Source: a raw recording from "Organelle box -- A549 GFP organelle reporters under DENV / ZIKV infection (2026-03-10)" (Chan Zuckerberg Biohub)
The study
Live A549 human lung adenocarcinoma cells, each well carrying one GFP-tagged organelle marker, were imaged in 3D every 6 h on a spinning-disk confocal in two uninfected wells, one Dengue-virus well and one Zika-virus well.

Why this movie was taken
It is one of 32 uninfected control fields (wells A1 and B1) for the NPM1 marker; this one is from well B1. Fields of one well may overlap and are not independent replicates. Nobody chose it for what it shows, and it may be uneventful. Left panel: GFP-tagged NPM1, a nucleolus marker, as a maximum projection that may not span the cells' whole depth, shown at gamma 0.7 with fixed contrast; the brightest parts can saturate. Right panel: label-free phase of the same field, one plane, reconstructed from brightfield. Scale 0.353 µm per pixel. There are only 4 frames, at 0, 6, 12 and 18 h after the first frame, so cells can move, divide or detach unseen between frames. No virus was added to this well and no channel reports infection. Bleaching, drift and focus were not corrected.

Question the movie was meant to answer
Without virus, what do the NPM1-GFP signal and the cells' number, shape and position look like over 18 h, and do they change?

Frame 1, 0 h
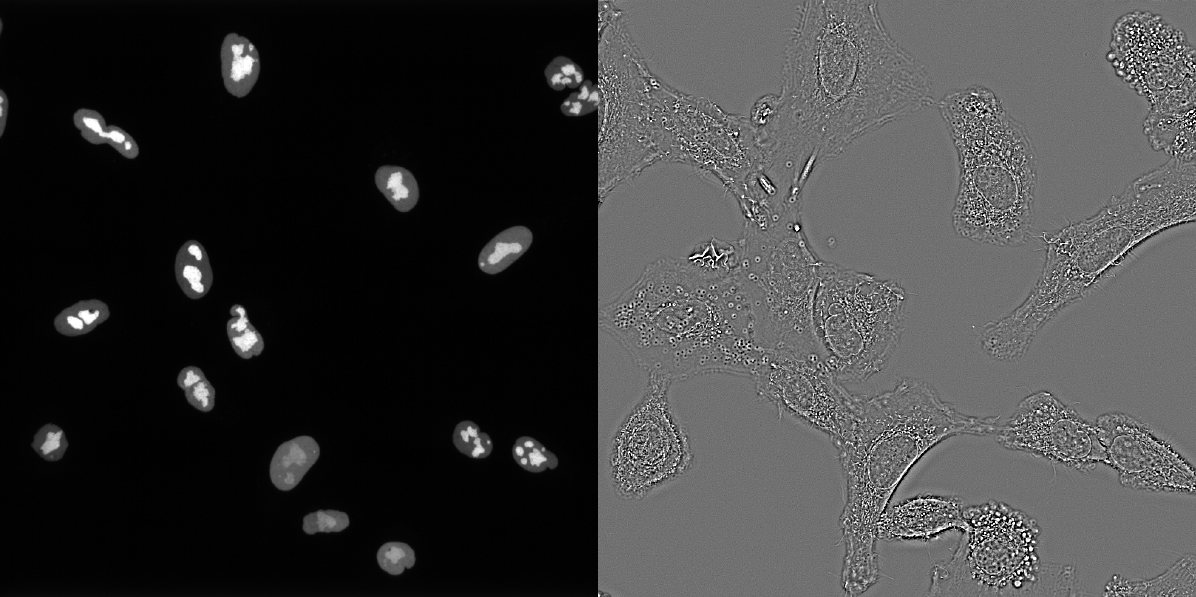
These A549 cells are in interphase and appear to be maintaining ribosome factories: in every clearly visible nucleus, NPM1-GFP is concentrated in one to several nucleoli over a weaker nucleoplasmic pool. From other work, NPM1 is a pentameric protein that condenses with rRNA and ribosomal proteins into the nucleolus's outer granular component [PMC5827731], where pre-ribosomal subunits mature. It exchanges continually with the nucleoplasm, and its nucleolar enrichment depends partly on ongoing rRNA synthesis. At mitosis nucleoli disassemble and NPM1 disperses; no nucleus shows that here.

The nucleoli are compact or irregularly lobed, as expected when several rDNA-bearing regions share fused bodies. Three nuclei near the bottom of the field hold NPM1 less strongly in nucleoli: theirs are only about 1.5 to 2 times brighter than the nucleoplasm, against about 3 to 6 times elsewhere, yet their nucleoplasm is as bright as in most neighbours or brighter. Lower expression or greater depth alone should dim both pools, so NPM1 is probably partitioned differently in these cells. Lower rRNA synthesis is one possible cause and mild stress another; in other work, stress-induced oxidation releases NPM1 into the nucleoplasm [PMC5133708]. Several nuclei are pinched or bilobed, including one dumbbell whose nucleolar material runs through its neck. This fits the irregular nuclei of an aneuploid cancer line, but one frame cannot exclude overlapping or incompletely separated nuclei.

Phase shows a sparse culture, covering roughly half the field, of mostly spread, elongated cells with open space to migrate and divide. A few are rounder and covered in vesicles or blebs, possibly stressed. Without virus, the series tests how much nucleoli, nuclei and cell number vary on their own over 18 h.

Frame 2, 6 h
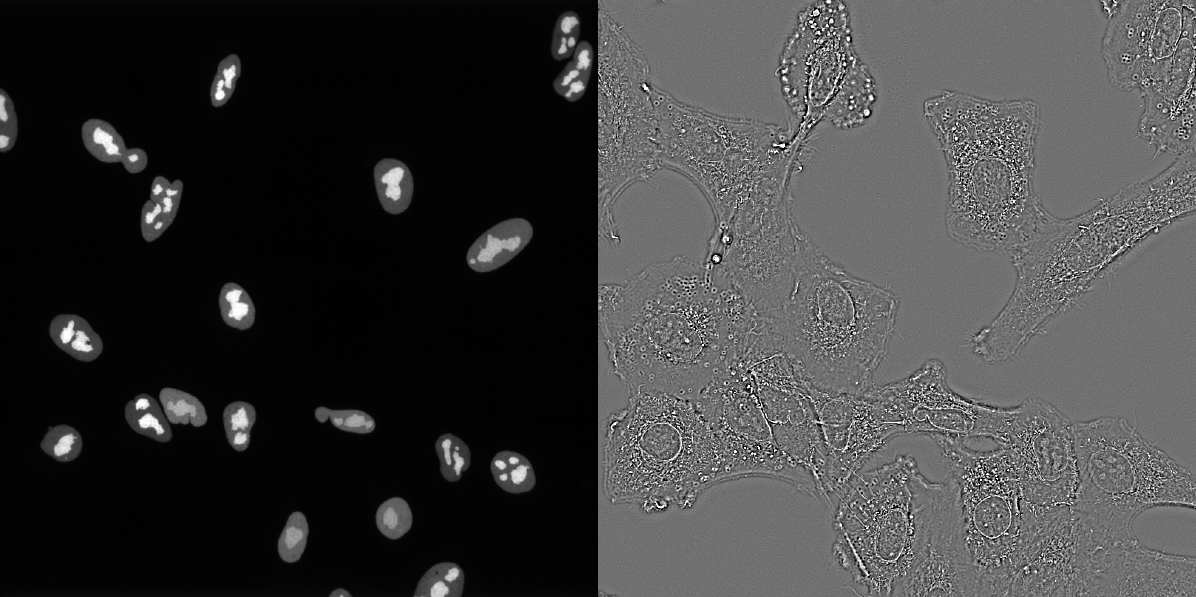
These cells keep their ribosome factories running while they migrate and reshape: every complete interphase nucleus still holds NPM1 in nucleoli, with no sign of dispersal. Cell shape changes in both directions. The rounded, vesicle-covered cells at the upper right and bottom have flattened and spread. In the upper-right pair, the nucleus that is complete in both frames has stretched from about 13 to 18 µm and narrowed, with no clear gain in area, so spreading has probably elongated it rather than flattened it wider. The earlier suggestion of stress now fits a reversible state better. Meanwhile the broad top cell has retracted into a narrow, vesicle-rimmed body, and its nucleus has narrowed from about 14 to 8 µm, with its nucleoli narrowing too. Retraction is the simplest reading; a division whose other daughter lies out of view cannot be excluded.

About 21 nuclei are now in view, against about 18; those lying wholly inside the field rise from 15 to 18. Four rather than three show weak nucleolar enrichment, and two smaller ones of this kind have replaced the large one, so that cell may have divided, but cells entering from the edges could also explain the rise, and no mitosis was caught. The likely former dumbbell is now a large nucleus with a small attached bud, which favours persistent lobulation over a quickly finishing division. Several central nuclei cannot be matched with confidence after 6 h.

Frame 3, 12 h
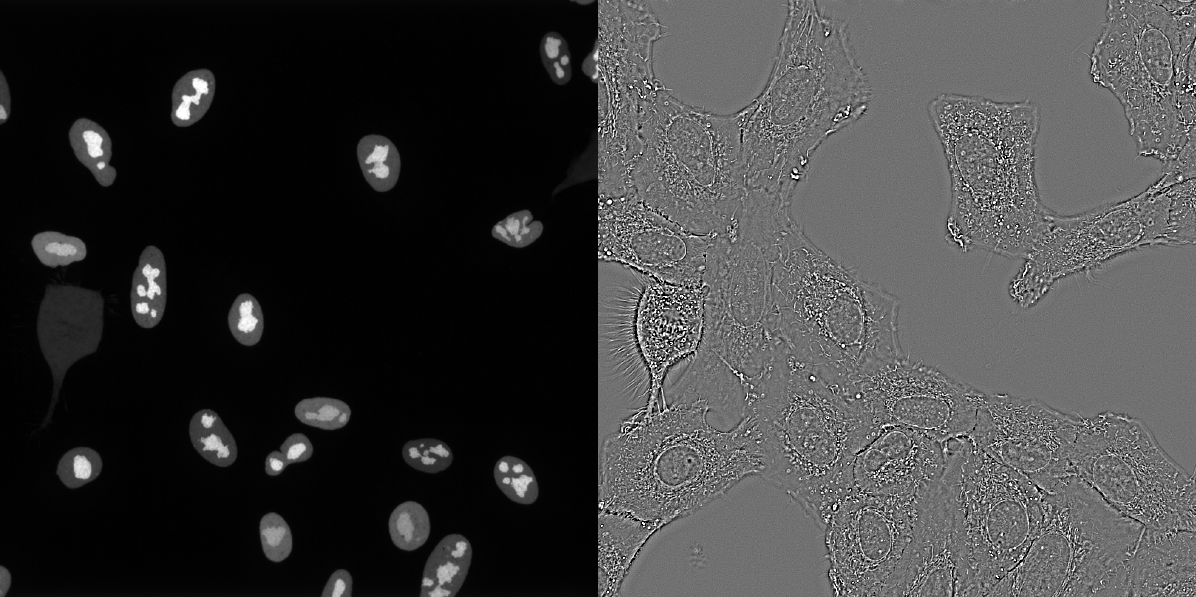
At least one cell appears to have entered mitosis and dismantled its ribosome factory. At the left, NPM1-GFP now fills a whole cell body and its tail as a faint, even haze, with no nucleus or nucleoli and only a small, slightly darker streak at the centre, where condensed chromosomes may exclude it. Phase shows the body contracted, with retraction fibres holding its former footprint. This fits nuclear envelope breakdown releasing NPM1 into the cytoplasm. In other work, CDK1 shuts down rRNA synthesis at this stage [PMC4449194] and phosphorylates NPM1. A dying, leaky cell is less likely given the intact outline. It is probably the bright interphase cell seen there at 6 h. A similar haze at the right edge may be a second mitotic cell.

The other nuclei, now about 22, retain nucleoli while reshaping. The narrowed top cell has spread again and its nucleus has widened back to about 14 µm. On the right, the nucleus in the long cell is grooved and its projected area is more than 40% smaller. Nuclear crumpling under changing cell tension would do this, but it could also be a daughter or another cell that moved in. The budded nucleus now has a broader neck, strengthening the lobulation reading. One weakly enriched nucleus has probably lost its end-knob, while a central nucleus now has a deep waist, so lobes form as well as resolve.

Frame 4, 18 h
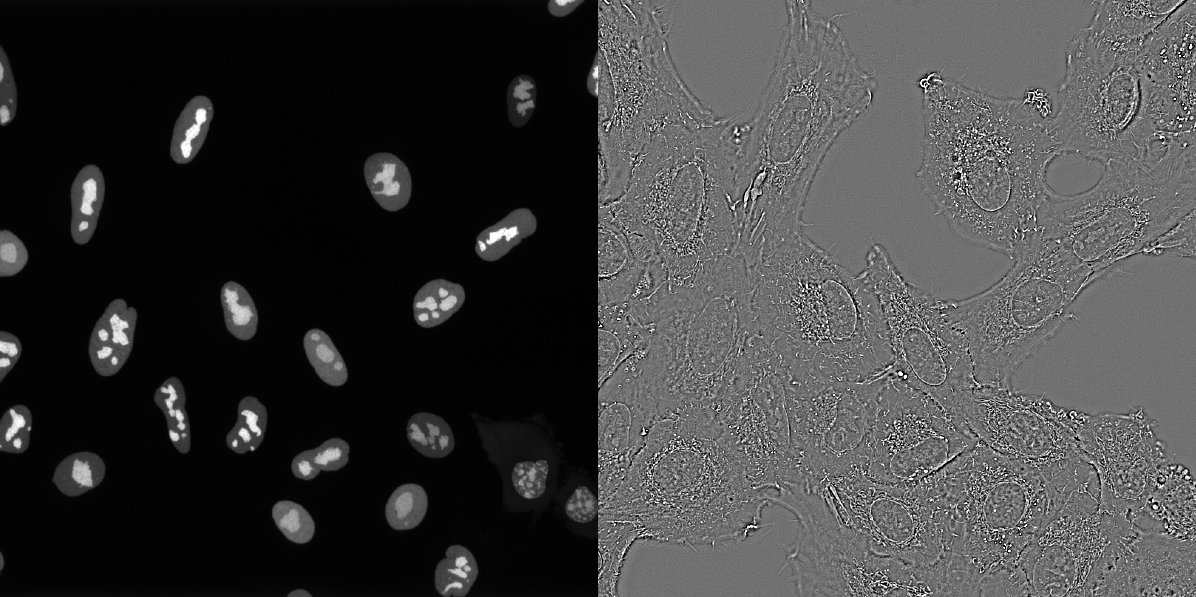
Two neighbouring cells at the lower right are probably daughters that have just left mitosis and are rebuilding their ribosome factories. Each nucleus holds NPM1-GFP in a coarse mosaic of small bodies, while a faint haze remains in the cytoplasm, clearest in the left cell; phase shows that cell spreading and its partner still vesicle-covered. In other work, NPM1 re-enters after the nuclear envelope reforms, and prenucleolar bodies fuse into nucleoli as rRNA synthesis resumes. Adjacent hazy pairs also occur in other uninfected fields, one of them still joined at a narrow waist, which favours mitotic exit over infection or damage. The bright interphase nucleus there at 12 h is a likely parent: the daughter nucleus fully in view is smaller, about 140 against 190 µm², and carries about half its projected NPM1 signal. Stress with NPM1 leakage is less likely but remains possible.

The hazy left cell is gone. New nucleolated nuclei nearby, including two at the left edge, could be its daughters, though migration or detachment cannot be excluded. About 27 nuclei are now in view, against 22 plus the hazy cells, but most of the gain is nuclei cut by the field's edge. Those wholly inside stay at about 17, counting the mitotic cell, so this interval's count shows mainly edge traffic. The cells themselves have spread further into the gaps, covering about three quarters of the field against two thirds.

The upper-left nucleus has absorbed its bud into a smooth, elongated outline, so its lobulation was reversible; the central two-lobed nucleus still keeps its waist.

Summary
These A549 cells concentrate NPM1-GFP in nucleoli, where, from other work, NPM1 helps condense the granular component that matures pre-ribosomes and exchanges with the nucleoplasm. At 0 h every clearly visible nucleus held nucleoli, usually several and often lobed. Through 18 h, interphase nuclei kept them while cells migrated and changed shape. Rounded, vesicle-covered cells had spread by 6 h, and the top cell retracted at 6 h and re-spread by 12 h, its nucleus narrowing from about 14 to 8 µm and widening again.

At 12 h one contracted cell showed NPM1 throughout its body with no nucleus or nucleoli, as expected after nuclear envelope breakdown. At 18 h two neighbouring cells held NPM1 in many small nuclear bodies with residual cytoplasmic haze, probably daughters rebuilding nucleoli. These are different cells, so the disassembly-and-reassembly cycle is inferred. Nuclei in view rose from about 18 to 21, 22 and 27, but those wholly inside the field went 15, 18, 17 (with the mitotic cell) and 17. Some proliferation is likely, yet the later rise is mostly edge-cut nuclei. Cell cover rose from about half to three quarters of the field.

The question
The movie answers partly. Without virus, NPM1-GFP stays nucleolar in nearly all cells in all four frames, while nucleolar number, shape and enrichment differ between cells. Exceptions are the hazy left cell and possible second cell at 12 h, and the mosaic pair at 18 h. Hazy pairs also occur in two other uninfected fields, so an infection comparison must allow for such cell-cycle redistribution. Cells change position and shape in every interval, and the field fills from 0 to 18 h. No widespread loss of cells is seen. Division rate, individual fates and brightness trends remain unresolved, because of 6 h gaps, open edges, saturation and uncorrected bleaching and focus. One field cannot represent the well.

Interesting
1. The upper-right pair at 0 h was adjacent, small-nucleated and vesicle-covered, then spread by 6 h. A vesicle-covered cell at the bottom touched a neighbour with a similarly small nucleus and equally weak nucleolar enrichment, as sisters might. The similar surface of one probable daughter at 18 h suggests that some "stressed" cells are recently divided. Confidence is low, since the top cell showed vesicles at 6 h without an evident division, and in another uninfected field an apparently undivided cell had them at 0, 6 and 18 h. Imaging every 5–10 min with a histone and a death marker would test this.

2. The upper-left nucleus was a dumbbell at 0 h and carried a bud at 6 h, a broader neck at 12 h and a smooth outline at 18 h, suggesting that lobulation is reversible and perhaps driven by cytoskeletal tension. Its steady projected NPM1 signal supports one nucleus throughout. Another nucleus stayed two-lobed from 12 to 18 h. Confidence is moderate, because identity rests mainly on position. Tracking lamin while inhibiting myosin would test the cause.

3. Three nuclei at 0 h and four in each later frame hold NPM1 weakly in nucleoli, about twofold over nucleoplasm against about three- to sixfold in most cells. Their nucleoplasm is not dimmer, so low expression or depth alone does not explain them; altered partitioning, perhaps from lower rRNA synthesis or stress, fits better. Similar nuclei occur in two other uninfected fields, so this is not a sign of infection. The state is clear, its cause and inheritance uncertain. Full-depth lineage imaging, total NPM1 staining and nascent-rRNA labelling would separate these.

